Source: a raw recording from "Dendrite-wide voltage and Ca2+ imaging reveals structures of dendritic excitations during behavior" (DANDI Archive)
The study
The authors image voltage and calcium together across dendrites of mouse hippocampal neurons, through an implanted prism giving a side view of the dendritic tree, while the mouse behaves. AAV delivers Voltron2 (voltage, loaded with JF608 dye) and GCaMP8m (brighter when calcium rises).

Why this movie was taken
It is one of several recordings from different mice, collected to study how electrical and calcium signals are organised across dendrites. It was not picked for its content and may be uneventful. The animal is a male C57BL/6J, 101 days old; the region is CA2. Only GCaMP8m is shown, not the 1 kHz voltage channel. Top: fluorescence, fixed contrast. Bottom: same field, dF/F against each pixel's 30th percentile in this clip, -1% black to +42% white; leftover motion can outline edges and specks. One-photon spinning disk, about 41.5 Hz, 12 raw frames averaged per frame (about 0.29 s), so fast events are blurred. The clip is 200 frames, 0 to 57.52 s, about a tenth of the recording, rigidly motion-corrected. No scale, and no usable behaviour or reward times. The picture may be rotated or mirrored.

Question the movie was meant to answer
Does calcium change in the labelled dendrites during behaviour and, if so, when, where, and how widely?

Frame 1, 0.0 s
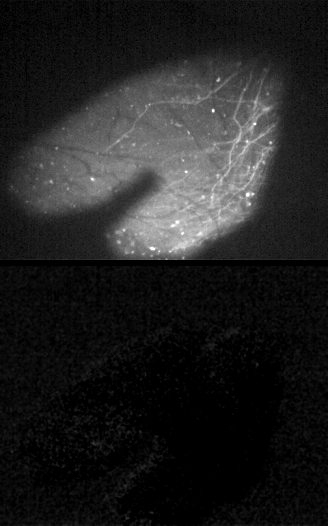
The labelled hippocampal neurons in CA2 are seen from the side, so their dendrites run in the imaging plane: thick, roughly parallel branches bundle along one flank of the field, finer ones cross near the base, and one long, isolated process runs far into sparsely labelled neuropil. The dark, branching lines are probably blood vessels absorbing light. The bright puncta could be out-of-plane processes, varicosities or aggregated indicator, and cannot be assigned from one frame.

In hippocampal pyramidal neurons generally, synaptic input depolarises dendrites, and back-propagating spikes, NMDA receptor currents and dendritic plateaus let calcium in through NMDA receptors and voltage-gated channels. GCaMP8m binds that calcium and brightens, then dims as pumps and buffers clear it. The experiment asks whether such entry stays in single branches or spreads through whole trees and across cells during behaviour.

At the start the dendrites are quiet. Branches are visible from resting indicator fluorescence, yet none stands out in dF/F. The densely labelled flank sits below its own baseline, but so does the tissue between its dendrites, so this is a diffuse background or focus change and says little about dendritic calcium. The faint patches at the tissue margin and around the dark notch follow no dendrite, so probably reflect motion or background changes too.

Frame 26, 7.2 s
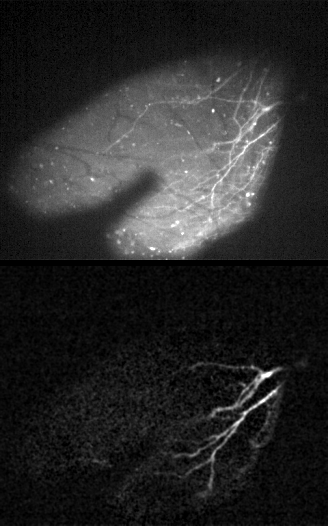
Calcium has risen through whole branching dendrites rather than at isolated spots. After nearly seven quiet seconds, two trunks entering from the densely labelled flank and their daughter branches brighten together within one 0.29 s frame. The signal is strongest in the trunks and fades outward into fine daughters and a thin upper branch. The long process reaching into sparse neuropil stays at baseline, as do the other thick dendrites crossing the bundle, arguing against motion or a shared background change and suggesting that these belong to a different cell. A looping branch beside the trunks rises only faintly.

This pattern suggests a burst of somatic spikes back-propagating and opening voltage-gated calcium channels, perhaps with a plateau. Dendritic initiation remains possible, because the frames are too slow to show direction and dF/F also depends on background and focus. The trunks could belong to one neuron branching outside the field, or to two co-active cells.

The flank's earlier below-baseline signal lifted diffusely without following dendrites, so it reflected focus or background rather than calcium.

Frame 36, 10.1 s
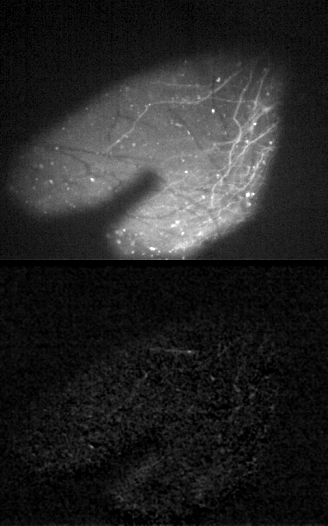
The dendrites have cleared their calcium quickly and together: one frame after the peak, at 7.5 s, both trunks are down to about a seventh of their rise and the daughters are dark, and by 7.8 s no branch is left glowing. Calcium entry must therefore have stopped across the tree at about the same time, after which buffering and pumps (extrusion across the plasma membrane, uptake into the ER) let GCaMP8m unbind. Such a fast fall fits a brief spike burst or short plateau and weakens the case for depolarisation lasting seconds, though frame averaging hides the true decay.

About two quiet seconds follow. Then, from 9.8 s and more strongly at 10.1 s, a short stretch of a thin process near the upper tissue margin brightens to about 5% dF/F, while the previously active trunks stay silent and the long process and its neighbours are barely above baseline. This process was not part of the 7.2 s event, so it probably belongs to another cell, with local calcium entry or the first sign of a wider event. The tissue moved slightly at 9.8 s, but similar shifts at other times leave this process dark, so motion is a poor explanation. The shading beside the notch does follow the motion.

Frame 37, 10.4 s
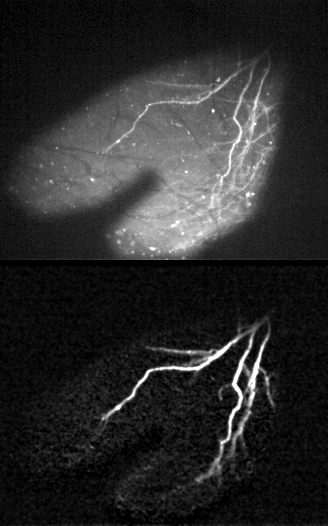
Calcium has now flooded most of a second dendritic arbor within one 0.29 s frame, while the two trunks that filled at 7.2 s stay dark. Three main branches go from near baseline to at or near the +42% display ceiling, along with thinner daughters, a small curl and the long process out to its forked far end. The branches converge at the upper edge of the flank, so they probably belong to one neuron whose dendrites intermingle with those of the earlier one. This probably reflects a strong spike burst, perhaps with a plateau, opening voltage-gated and NMDA receptor channels. The signal weakens in several thin or distal branches, which could mean less calcium entry there or poorer focus.

The thin process that brightened from 9.8 s lies exactly on an upper daughter of this arbor, so it probably belongs to this neuron. Its calcium began to rise about two frames, roughly half a second, before the full event, with only a trace in the parent branches one frame before. Local synaptic input or a branch spike may have helped trigger the burst; in CA2 slices, distal input drives output through local dendritic sodium spikes (PMC4270080). One instance cannot separate that from coincidence, and the voltage channel would be needed to show initiation.

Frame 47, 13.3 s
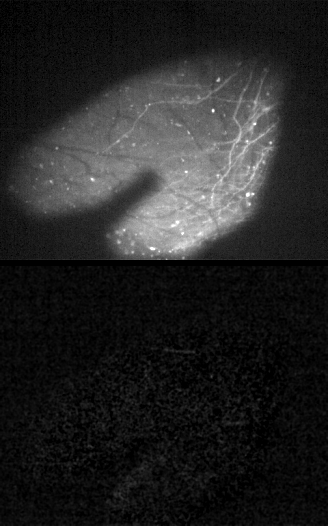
The three-branch arbor has cleared nearly all the calcium from its burst, and entry must have stopped across its branches at about the same time. The main branches fall from the display ceiling to a faint trace within about 0.6 s and reach baseline by 11.9 s. The small curl and most thin daughters fade from view first, while the stretches nearest the convergence remain visible longest. Thin dendrites may extrude calcium faster because they have more membrane per volume, but their smaller peaks would also disappear sooner. As at 7.2 s, this argues against a depolarisation lasting seconds.

At 13.0 and 13.3 s the thin upper daughter of this arbor brightens weakly again, to about 2% dF/F, without its parent branch. This is the same stretch that rose before the burst, and the tissue is no more displaced than usual, so it is probably local calcium entry, perhaps synaptic. If so, such entry need not accompany an arbor-wide burst in the same frame. The signal is small, and a short faint streak also appears in the bundle, so the reading remains tentative.

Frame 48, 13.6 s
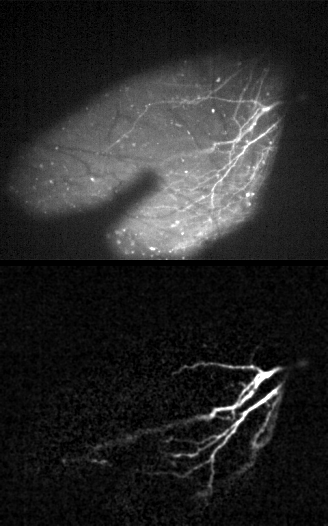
The trunk-pair neuron, last active at 7.2 s, has fired again: calcium fills its two trunks, looping branch, thin upper branch and many daughters within one 0.29 s frame, from a cleared baseline. The three-branch arbor that burst at 10.4 s stays dark, so the two intermingled trees respond separately. Because much the same tree is recruited as at 7.2 s, this looks like a repeating whole-arbor response, probably a spike burst that back-propagates, perhaps with a plateau. The two main trunks head toward each other past the flank's edge, supporting one parent neuron, though their junction is not visible and two synchronised cells remain possible.

This burst is stronger than the last. The trunks reach the display ceiling and the tree fills farther, into a long branch toward the notch that hardly rose at 7.2 s, while fine tips and the looping branch rise less. The notch branch looks blurred, so poorer focus probably contributes there.

The thin process lit at 13.3 s belongs to the other arbor and is dark again, so that weak local rise was not followed by a burst of its own tree.

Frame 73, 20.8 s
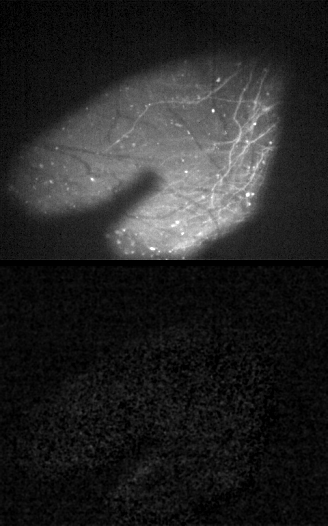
A third set of dendrites filled with calcium soon after the trunk-pair neuron fired. By 14.5 s its trunks had cleared; at 14.7 s several wavy, roughly parallel branches fanned out from the flank along other paths, strongest near the flank and fading toward their tips. A faint spot well beyond the flank, apart from the trunk pair's own, rose with them and could be a proximal trunk or soma, so they may belong to one further neuron firing a brief spike burst with back-propagation; several cells remain possible. Activity in neighbouring cells is therefore separate in time: each tree responds broadly, but not all trees together. The close succession could reflect shared input or circuit drive, but one pairing cannot exclude chance.

This set rose and fell within about a frame: it was dark at 14.5 s, reached about 19% dF/F at 14.7 s and was nearly back at baseline by 15.0 s. At 19.4 s the same branches rose again for a single frame, to about 4%, while both other trees stayed silent, probably one or a few spikes. Otherwise no branch stands out through 20.8 s. The faint haze along the flank margin, and later beside the notch, follows no dendrite and probably reflects motion or background.

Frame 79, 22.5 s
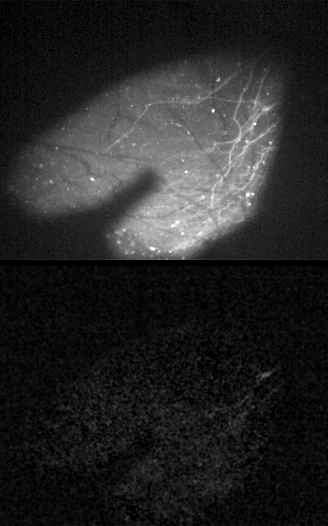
Calcium filled the three-branch arbor that last burst at 10.4 s, and cleared almost at once. All branches were quiet at 21.7 s; at 22.0 s the long process into sparse neuropil and the two branches running down the flank brightened together, and by 22.3 s all were at baseline. The event was smaller than at 10.4 s, about a third of that peak, with the curl and thin daughters barely detectable, so it probably reflects fewer back-propagating spikes and no sustained plateau. Calcium in the long process was at least as strong near its far end as near the convergence, so entry need not fade with distance.

At 22.5 s, a short segment at the flank margin and thin branches trailing from it rose weakly along the paths of the trunk-pair neuron, so this is probably the start of a response in that second cell, half a second after the first. The close succession hints at shared drive, but could still be chance.

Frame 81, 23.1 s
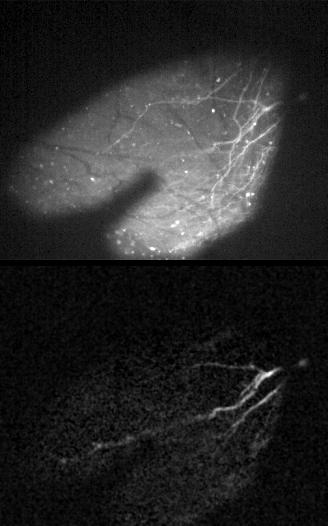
The trunk-pair neuron has produced its strongest tree-wide calcium event so far. Its upper trunk and some branches rise weakly at 22.5 s; by 22.8 s calcium fills both trunks, their daughters, the looping branch, the thin upper branch and the branch toward the notch, with trunks at the display ceiling. The three-branch arbor, active at 22.0 s, is dark again. This probably reflects a spike burst, perhaps with a plateau. The 22.0 and 22.8 s events, in different cells, form a close pair like those at 13.6 and 14.7 s, again only a hint of shared drive.

By 23.1 s most entry had stopped. Fine daughters of the lower trunk keep only about an eighth of their peak, while the notch branch, which rose by a similar amount, keeps nearly a third. Smaller peaks alone therefore may not explain fast clearance; thin dendrites may extrude calcium faster, though the notch branch's blur hides its true amplitude. A spot beyond the flank, in line with the upper trunk, keeps nearly three quarters of its signal while the trunk falls much further, fitting a larger compartment such as a thick trunk or the soma.

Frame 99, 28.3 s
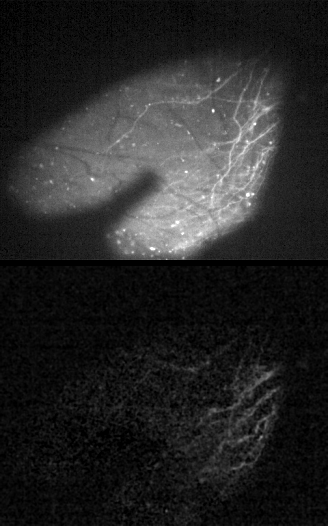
The trunk-pair neuron finished clearing its burst by 24.0 s, including the notch branch that had lingered. The spot beyond the flank also dimmed, fitting a calcium-filled trunk or soma rather than fixed debris. No branch stands out for the next four seconds.

At 28.3 s calcium rises in several neurons at once. The wavy branches lower on the flank, which filled at 14.7 s, are the strongest, at about 8% dF/F; the trunk pair rises to about 3%, and the three-branch arbor to about 2%, only just above its noise. The likeliest cause is shared input driving a few spikes in each cell, perhaps with the three-branch neuron only beginning to respond when the frame ended. Motion or focus is a poor explanation, because the tissue is not displaced in this frame and the brightening follows the paths of the three active trees rather than everything visible at rest. The trunk pair's distal notch branch, strong at 23.1 s, is barely visible, consistent with a much weaker response than its burst. Which cell began first cannot be told within one 0.29 s frame.

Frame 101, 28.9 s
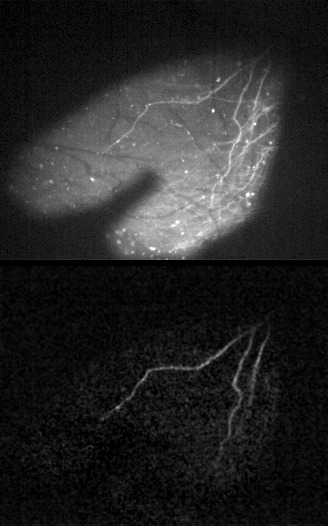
The neuron with the long process into sparse neuropil has fired a strong, brief event across its arbor. From a trace at 28.3 s, calcium reaches the display ceiling at 28.6 s in that process and two flank branches, also filling thin side branches and a small curl. This most likely reflects a burst of back-propagating spikes, perhaps with a plateau. By 28.9 s only the main branches glow weakly, so most entry has ended; the long process remains visible nearly to its far end, while fine daughters have faded.

The three cells active at 28.3 s part ways. The trunk pair is back at baseline by 28.6 s, the wavy lower branches hold about 7% through that frame and fall by 28.9 s, and only the three-branch tree goes on to a full burst. A shared input may therefore have reached all three, with one cell crossing into strong spiking, though coincidence remains possible.

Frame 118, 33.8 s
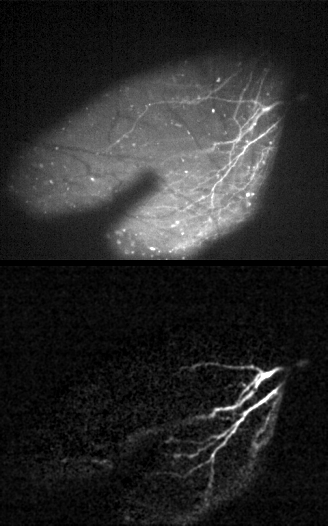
The trunk-pair neuron has fired another strong tree-wide event, after both main cells gave small responses of their own. The three-branch tree had cleared by 29.8 s. At 30.9 s the trunk pair rose weakly for one frame, to about 3% dF/F and mostly near the flank, while the three-branch tree stayed near baseline; at 32.4 s the reverse happened, with the three-branch tree rising to about 3% along its long process and both flank branches. Each was probably one or a few spikes, and their separation shows that these intermingled trees can respond one at a time.

By 33.8 s calcium drives both trunks to the display ceiling and fills their daughters, the looping branch, a thin upper branch and the blurred branch toward the notch, most likely through a back-propagating spike burst, perhaps with a plateau. The three-branch tree is dark.

The spot beyond the flank, in line with the upper trunk, brightens again with this arbor, strengthening its reading as a proximal trunk or soma of the same cell. A faint streak on the notch's far side also rises, possibly a distal continuation of the blurred branch, though the link is hidden and another neurite is possible. The weaker distal signal could reflect less calcium entry or poorer focus.

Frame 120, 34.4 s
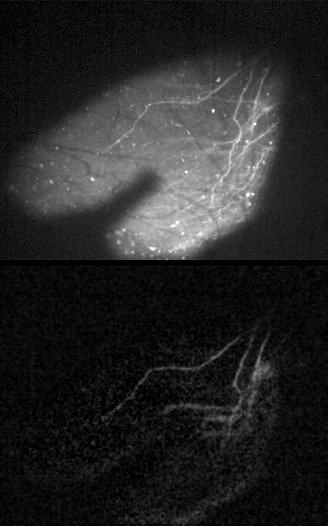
Three sets of dendrites took turns filling with calcium in successive 0.29 s frames. The trunk-pair neuron fell from the display ceiling to near baseline by 34.1 s, just as calcium saturated the three-branch neuron and filled its side branches. By 34.4 s that tree held only a faint trace along its main branches, while broad, blurred dendrites running across them, dark a frame earlier, rose weakly with a diffuse patch at the flank, so they probably belong to at least one other, out-of-focus cell.

Each tree probably fired a brief back-propagating burst; such fast clearance argues against prolonged plateaus. The close succession suggests shared excitation, perhaps with inhibition separating the cells, though chance remains possible. The same two neurons formed a close pair at 22.0 and 22.8 s in the reverse order, so a fixed firing sequence is unlikely.

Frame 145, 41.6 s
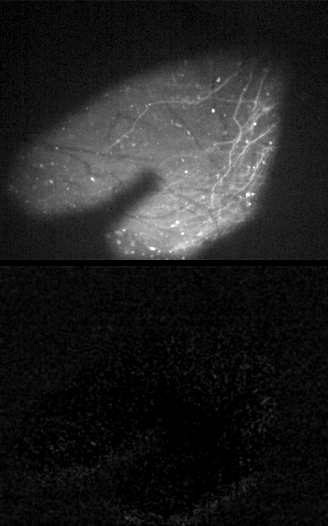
The intermingled dendrites stayed active in turn, with rests between. At 36.1 s one short, sharply bent branch low on the flank filled strongly, near the display ceiling at its bend, and was nearly clear by 36.4 s; the trunk pair rose only faintly beside it and the three-branch tree stayed dark. This could be local calcium entry in one branch, or the only in-view part of another cell's tree.

The three-branch neuron refilled by 36.7 s, strongly along its long process to near the far end, while its side branches rose little, suggesting fewer back-propagating spikes. At 37.0 s the blurred crossing dendrites seen at 34.4 s may have risen again, very weakly. At 37.9 s the trunk-pair neuron filled its trunks, daughters and thin upper branch and kept most of that calcium through 38.2 s, so its firing lasted longer or straddled both frames; the spot beyond the flank brightened with it.

After about two quiet seconds, the wavy branches of the 14.7 s set rose to about 8% at 40.5 s, with their own spot beyond the flank, and cleared in one frame. Neither main tree joined them. All were at baseline by 41.6 s.

Gaps of over a second make one cell directly triggering the next unlikely; shared fluctuating drive or independent firing would fit.

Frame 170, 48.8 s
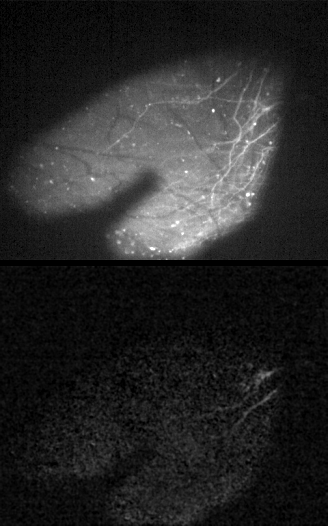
The trunk-pair neuron ended several seconds without a visible dendritic event by firing two small responses about a second apart. From a trace at 47.4 s, calcium rises at 47.7 s in both trunks, their daughters, the looping branch and the thin upper branch, to roughly a quarter of its stronger bursts, and the spot beyond the flank glows faintly. By 48.0 s the tree is back at baseline and it stays there for three frames. At 48.8 s the trunks and traces of their daughters rise again, to about half the previous response. The three-branch neuron stays dark both times, so this cell was recruited separately, probably by a few back-propagating spikes each time. The return to baseline in between rules out a single slowly clearing event and shows that pumping is as fast as before.

Faint haze also rose across the tissue from 41.6 s until about 47.4 s, by some 5% and almost equally on and off the labelled flank, without following dendrites. It could be calcium in unresolved neuropil, but a change in focus or blood absorption is equally possible.

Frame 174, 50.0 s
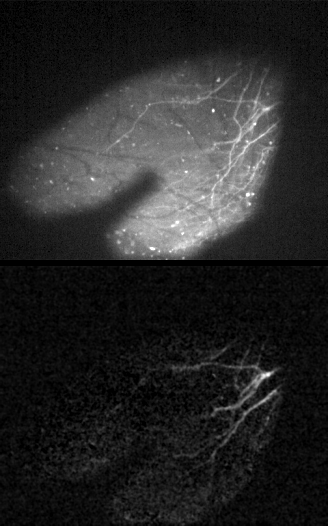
The trunk-pair neuron is firing again: at 50.0 s calcium rises from baseline within one 0.29 s frame in both trunks, their daughters and the thin upper branch, to about 9% dF/F, most likely through back-propagating spikes. It is strongest where the upper trunk enters from the flank and weakens toward the fine tips. The three-branch neuron shows only a faint rise, about 3%, in its upper branches, and its distal long process is barely above background, so it has either just begun to respond or fired very little. This is the first time both main trees are detectably active in the same frame since the weak shared rise at 28.3 s.

The small response at 48.8 s was gone by 49.1 s. At 49.4 s the wavy branches lower on the flank rose weakly for one frame, to about 5%, along the same paths as at 14.7 and 40.5 s and with no displacement of the tissue, so this was probably a few spikes in that other cell. Three sets of dendrites have therefore been active within about a second, each in its own frame at first, which fits a shared rise in drive but could be chance.

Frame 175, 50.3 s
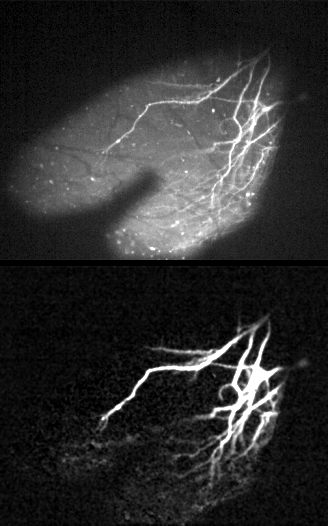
Both neurons are now filled with calcium together, the broadest co-activation so far. From 50.0 to 50.3 s the three-branch tree rises from faint traces to the display ceiling, along its long process to the forked far end, its two flank branches and the curl. The trunk-pair tree climbs from moderate to saturated, with the spot beyond the flank and faint patches toward the notch. The bent branch lower on the flank that filled at 36.1 s joins them at the ceiling, probably from at least one other cell, and the wavy set rises only slightly.

The trunk-pair cell looks earlier, but each frame averages 0.29 s, so both may have started nearly together. Because these trees have fired separately, a strong shared input driving bursts, perhaps with plateaus, is more likely than one joined cell. Population synchrony such as a sharp-wave ripple is possible but untested here.

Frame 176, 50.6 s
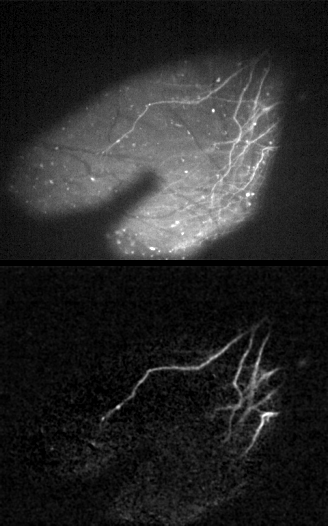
Calcium entry has largely ended in both neurons, and their shared event is already collapsing one frame after its peak. The three-branch tree keeps a moderate signal in both flank branches and along the long process to near its far end, while its curl and most side branches have gone dark. The trunk-pair tree has fallen further, to a dim, blurred trace with its daughters nearly gone, which fits its slightly earlier rise. So even this broad co-activation was probably a brief synchronous burst, not a plateau lasting seconds.

The branch lower on the flank is now the brightest structure, still near the display ceiling at its bend. Later or longer calcium entry would explain this and favours a separate cell, but a faint process seems to reach it from the trunk pair, so a branch with its own prolonged local entry remains possible. Clipped peaks prevent comparing true decay rates.

Two spots on the distal long process outlast their surroundings, perhaps local swellings that clear calcium more slowly.

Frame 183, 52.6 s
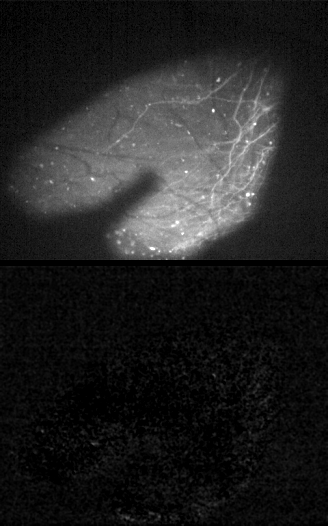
All the dendrites in the shared event have cleared their calcium, so the co-activation ended without a sustained plateau or an immediate second burst. The lower flank branch collapsed most steeply, from the display ceiling at its bend to a blurred trace by 50.9 s, while the three-branch tree, dimmer at 50.6 s, still glowed weakly along its long process and flank branches. The long process kept a faint trace at 51.2 s and was at baseline by 51.5 s.

My suggestion of prolonged local entry in the lower branch is therefore weakened: a brief, slightly later burst followed by fast buffering and extrusion fits better, though a focus change could exaggerate the drop. Whether it is a separate cell remains open. The two distal spots faded with their process, offering little support for slow-clearing swellings.

At 51.7 s a short, forked piece of dendrite low on the flank brightens alone for a single frame, to about 13% dF/F, while both main trees stay near baseline. The tissue does not shift, so this is probably real calcium entry, either confined to a branch or in the only part of another cell that lies in focus. No other dendrite clearly fires through 52.6 s; weak flank haze and a thin streak at 52.3 s vanish within a frame and are no firm evidence of calcium entry.

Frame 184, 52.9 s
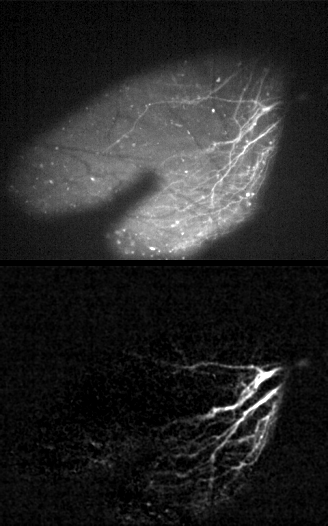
The trunk-pair neuron has fired another strong tree-wide event, 2.6 s after the shared one, and this time without the three-branch neuron. Calcium goes from baseline to the display ceiling in both trunks within one 0.29 s frame, and also fills the thin upper branch and many fine daughters fanning toward the notch. The most likely cause is a back-propagating spike burst, perhaps with a plateau. The three-branch tree's flank branches and distal long process stay dark, so the 50.3 s synchrony was not an obligatory coupling between the cells.

The wavy, parallel branches lower along the flank fill in the same frame, to about 15% dF/F. They follow the paths that rose without the trunk pair at 14.7 and 40.5 s, so they are probably another cell sharing this input rather than more of the same arbor. This is a different partnership from 50.3 s: the trunk pair can be recruited with the three-branch neuron, with the wavy set, or alone. The spot beyond the flank glows faintly with the trunks, as before.

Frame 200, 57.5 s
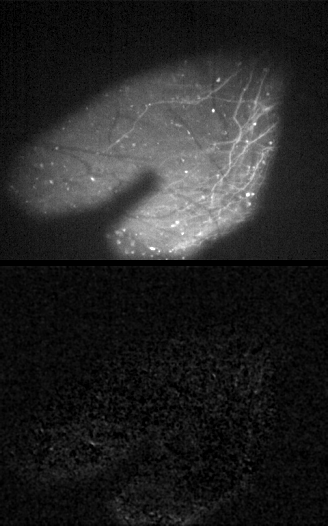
The trunk-pair neuron has cleared its burst and the whole dendritic population is resting as the clip ends. By 53.2 s the trunks had dropped to a quarter of their peak or less, while the wavy lower branches still held all of their calcium, about 15%, and a spot farther beyond the flank glowed with them; by 53.5 s they too were nearly clear. The later fall supports a separate cell that fired slightly later or longer than the trunk pair. Calcium entry in both stopped within a fraction of a second, again fitting brief spike bursts or short plateaus. No branch clearly rises again from 53.8 s to 57.5 s. Resting indicator fluorescence still outlines the dendrites, so bleaching or lost focus does not explain the silence. Faint specks across the notch persist while the trunks are silent, so they are probably motion or background.

Overall, calcium did change: mostly in brief, tree-wide events separated by rests, usually in one neuron at a time and occasionally shared by two or three. A few weak or short events were confined to one visible branch, but whether these were truly local or parts of out-of-view cells is open, and links to behaviour remain untested.

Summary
The labelled CA2 dendrites mostly rest at low calcium and, every few seconds, at least one neuron fills much of its visible tree. Back-propagating spike bursts, perhaps with plateaus, probably open voltage-gated and NMDA receptor channels; buffering, pumps and ER uptake then clear the calcium. Three intermingled sets of dendrites recur, each probably one neuron, although their junctions lie out of view. The trunk-pair arbor rose at 7.2, 13.6, 22.8, 33.8, 37.9, 47.7, 50.0–50.3 and 52.9 s, and weakly at 28.3, 30.9 and 48.8 s. The three-branch arbor, with its long process into sparse neuropil, rose at 10.4, 22.0, 28.6, 34.1, 36.7 and 50.3 s, and weakly at 32.4 s. The wavy set lower on the flank rose at 14.7, 28.3–28.6, 40.5 and 52.9–53.2 s, and weakly at 19.4 and 49.4 s. Strong events typically peaked within one or two 0.29 s frames and were near baseline within about a second. The strongest co-activation came at 50.3 s, and the dendrites were quiet at 57.5 s.

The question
The movie answers this partly. Calcium clearly changes in the labelled dendrites: no dendrite stands out at 0.0 or 57.5 s, calcium fills the trunk-pair arbor and its daughters at 13.6 s, and it is still clearing from the three-branch arbor at 28.9 s. The clear events spread through much of one visible tree, usually while the others stay dark. Sharing occurs: all three sets rise weakly at 28.3 s, both main trees and a bent lower branch fill at 50.3 s, and the trunk pair and wavy set fill at 52.9 s. A few events stay in one visible branch: a thin daughter of the three-branch tree at 9.8–10.1 and 13.0–13.3 s, the bent lower branch at 36.1 s (with only a faint trunk-pair rise), and a short forked piece at 51.7 s. Measured tissue shifts do not explain them, but they could be parts of cells out of view. Where each event starts, and whether any relates to behaviour, cannot be answered without voltage and behavioural records.

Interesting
1. The cells sometimes fire close together (22.0 and 22.8 s, 28.3–28.6 s, 33.8 and 34.1 s, 50.0–50.3 s, 52.9 s), with different partners and no fixed order. Shared excitation, with inhibition sometimes separating the cells, could explain this; chance could too. Confidence is low to moderate. Cross-correlating the full recording against time-shuffled events, with local field potential for ripples, would test it.

2. A thin upper daughter of the three-branch tree rose about two frames before the 10.4 s burst, then again at 13.0–13.3 s with no burst of its own tree. Local synaptic entry or a dendritic spike could do this; in CA2 slices, distal input drives output through local dendritic sodium spikes (PMC4270080). Confidence is low, because the rises are only 2–5% and few. Branch-by-branch voltage at full speed would test it.

3. Fine daughters often faded before their trunks. At 23.1 s they kept about an eighth of their rise, while a notch branch with a similar peak kept nearly a third, and the difference also held in the weaker 37.9–38.2 s event. Higher membrane area per volume could speed extrusion, but focus and trunk background leave confidence low to moderate. Decay fits on full-rate data against branch diameter, followed by pump block in slices, would test it.

